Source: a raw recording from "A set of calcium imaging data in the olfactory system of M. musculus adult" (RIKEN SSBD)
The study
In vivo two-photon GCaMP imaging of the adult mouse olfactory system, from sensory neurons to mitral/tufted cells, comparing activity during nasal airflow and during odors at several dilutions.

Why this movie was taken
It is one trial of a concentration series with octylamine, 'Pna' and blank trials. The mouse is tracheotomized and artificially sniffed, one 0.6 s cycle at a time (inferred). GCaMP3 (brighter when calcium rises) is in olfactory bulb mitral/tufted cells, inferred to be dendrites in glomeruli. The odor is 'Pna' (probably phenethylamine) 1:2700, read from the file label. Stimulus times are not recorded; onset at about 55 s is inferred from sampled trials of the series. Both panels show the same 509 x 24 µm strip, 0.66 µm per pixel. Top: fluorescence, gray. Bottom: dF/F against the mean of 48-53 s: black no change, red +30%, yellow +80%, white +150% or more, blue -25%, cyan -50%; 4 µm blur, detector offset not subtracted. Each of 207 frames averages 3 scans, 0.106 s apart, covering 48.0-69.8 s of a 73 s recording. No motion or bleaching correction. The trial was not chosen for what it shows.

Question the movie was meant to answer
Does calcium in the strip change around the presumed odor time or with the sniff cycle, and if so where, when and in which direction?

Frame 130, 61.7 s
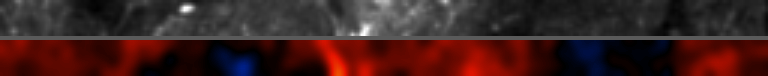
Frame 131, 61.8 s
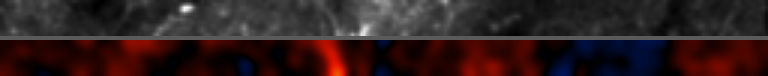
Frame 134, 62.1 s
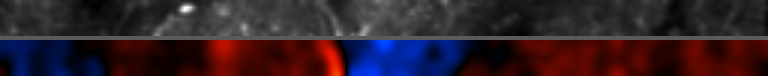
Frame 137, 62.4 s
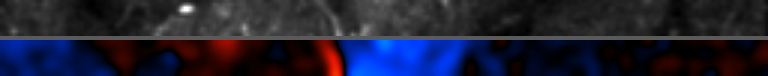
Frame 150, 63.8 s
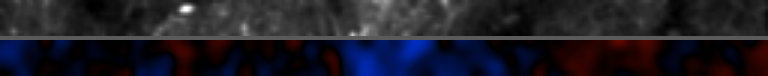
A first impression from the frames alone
The strongly driven glomeruli skip an airflow beat that their neighbours keep. Frames and notes: the mid-strip and strip-end tufts have no crest near 62.0 s, and mid-strip has almost none at 62.6 s. Neighbouring tufts crest at +10 to +17% near 62.0 s, so the sniff itself did not stop. Mid-strip crests then return in steps (-16, -9, -3, -1%, then above zero by 65.6 s). The blank also sits low but keeps its crests. Inference: after strong odor drive, the airflow channel in the same glomerulus is gated off for about two sniffs, by presynaptic inhibition, receptor adaptation or postsynaptic inhibition. Alternative: the decay of odor calcium hides a small crest at 62.0 s, though this explains 62.6 s less well.

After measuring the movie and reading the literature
Odor-driven glomeruli briefly lose their airflow beat
In one trial, just after the odor ended, two strongly responding patches of a mouse's olfactory bulb almost stopped pulsing with each artificial sniff for about two sniffs while tissue beside them kept pulsing, and the pulse grew back over two to three seconds.

Each artificial sniff of clean air makes mitral/tufted dendrites brighten slightly, about ±12% in the mid-strip glomerulus and ±8% at the strip end, every 0.599 s. This odor lifts both. When it ends near 61.4 s, both fall below baseline and almost stop beating.

The observation holds, in 2 of 5 regions of this one trial. The mid-strip beat is 7% of normal at 62.0 s, 28% at 62.6, 53% at 63.2 and 94% at 65.3. The other three regions keep 1.07 to 1.21 of theirs, so the sniff did not stop. The steep fall does not hide a crest. Other windows of 0.9-1.2 s, the untouched gamma and the color panel agree; a 1.8 s window blurs the loss at 62.0 s but still gives 0.30 at 62.6 s. The same test in quiet periods finds nothing in 350 windows. Three-scan averaging acts on all regions alike and cannot remove the beat from two of them. 'Skips a beat' understates a graded recovery.

The interpretation is only partly supported. Across five movies, 4 of 25 region-trials lost the beat: these two, and the right edge in 2 of 3 octylamine trials. All four had been strongly driven, but 4 of 8 strongly driven region-trials kept at least 0.63, including the most driven of all. A bin beside mid-strip with similar drive also kept its beat. Tufts in octylamine 1:300 lost theirs while mildly suppressed and never excited. Falling below the baseline trough is not enough either: the blank's two glomeruli did so and kept 0.72-0.75. The same two glomeruli lost the beat after offset in 0 of the 4 other movies.

Seen, then: a brief, local loss of the airflow beat after some strong responses. Untested: its cause. I infer post-excitatory suppression at about 60%. Sensory-neuron adaptation, presynaptic inhibition and postsynaptic inhibition cannot be separated from postsynaptic calcium. Lower indicator sensitivity at low calcium may exaggerate it, and no other trial reaches the same level as a full control. A flow change at valve closing may add a little.

The nearest paper I opened, PMC8059884, ties glomerular suppression below baseline to reduced glutamate input. What is left as new is the clean-air beat disappearing and returning after odor in some glomeruli but not their neighbours. The likely source paper could not be read and its traces may show it. Repeats of this odor, and imaging of sensory terminals with and without GABA-B block, would decide.

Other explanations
1. Decay of odor calcium hides a normal crest (<3%): synthetic and injection controls recover it.

2. Indicator nonlinearity at low calcium (about 15% as the whole cause, probably a contributor). Against: at -29% and -27% the beat relative to local fluorescence is 0.026 at 62.3 s and 0.108 at 63.5 s. For: no other trial reached this level in mid-strip, and the earlier point lies closer to the falling phase, so there is no full level-matched control.

3. Sniff pump or flow change at valve closing (about 5% as the whole cause). Against: 3 of 3 neighbouring regions keep the beat. For a part: the blank's beat dips to 0.72-0.75 in the same two regions.

4. Motion, focus or repeated frames (<2%): shifts about 0.1 pixel, none repeated.

5. Clearing odor tail saturating input (about 8%): hard to reconcile with calcium 30% below baseline.

6. Suppression from other glomeruli or centrifugal input (about 15%): supported by beat loss without prior excitation in the octylamine 1:300 tufts.

7. Processing. Three-scan averaging (0.106 s per frame) leaves about 5.7 samples per sniff and would act equally on all regions, so it cannot erase the beat in only two. Gamma and light smoothing were checked. The strip is one plane 24 µm wide, so activity elsewhere in these glomeruli is unseen. The movie starts at 48 s, so earlier history is unseen.

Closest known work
Nearest: PMC8059884 (opened by passages). Suppressive calcium responses in mitral/tufted glomeruli nearly always came with reduced glutamate input, discussed as sensory-neuron adaptation, receptor-level inhibition or less external-tufted drive. Same: glomerular suppression below baseline. Differs, and left as new: loss and graded return of the clean-air beat after odor offset in some glomeruli beside others that keep it.

PMC4585128 (opened by passages): after 30 s of odor, glomerular responses fall for minutes, attributed to sensory-neuron adaptation. Differs: test odor, not airflow; minutes, not seconds.

PMC6597857 (opened by passages): artificial inhalation; detecting suppression depends on baseline activity. No after-odor beat in the passages.

PMC3027679 (opened by passages): clean airflow entrains mitral/tufted cells in rats. No post-odor loss in the passages.

PMC13116878 (opened by passages): basal glomerular activity depends partly on airflow; cites Iwata 2017.

PMC3578271 (opened by passages): juxtaglomerular neurons with OFF and inhibited responses.

PMC3432043 (opened by passages): respiration-related spike patterns attributed mainly to afferent input.

PMC5719977, PMC8275716 (opened): searched words gave nothing useful.

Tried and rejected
Decay masking, motion and repeated frames rejected by measurement. Sniff failure rejected as the whole cause. 'Strong drive always causes loss' rejected: 4 of 8. 'Below the trough always means loss' rejected: 3 of 5. Indicator nonlinearity alone disfavoured, not excluded. My first count of 3 of 3 octylamine edge losses was cut to 2 of 3 after a check. Ten literature searches did not find this exact effect.

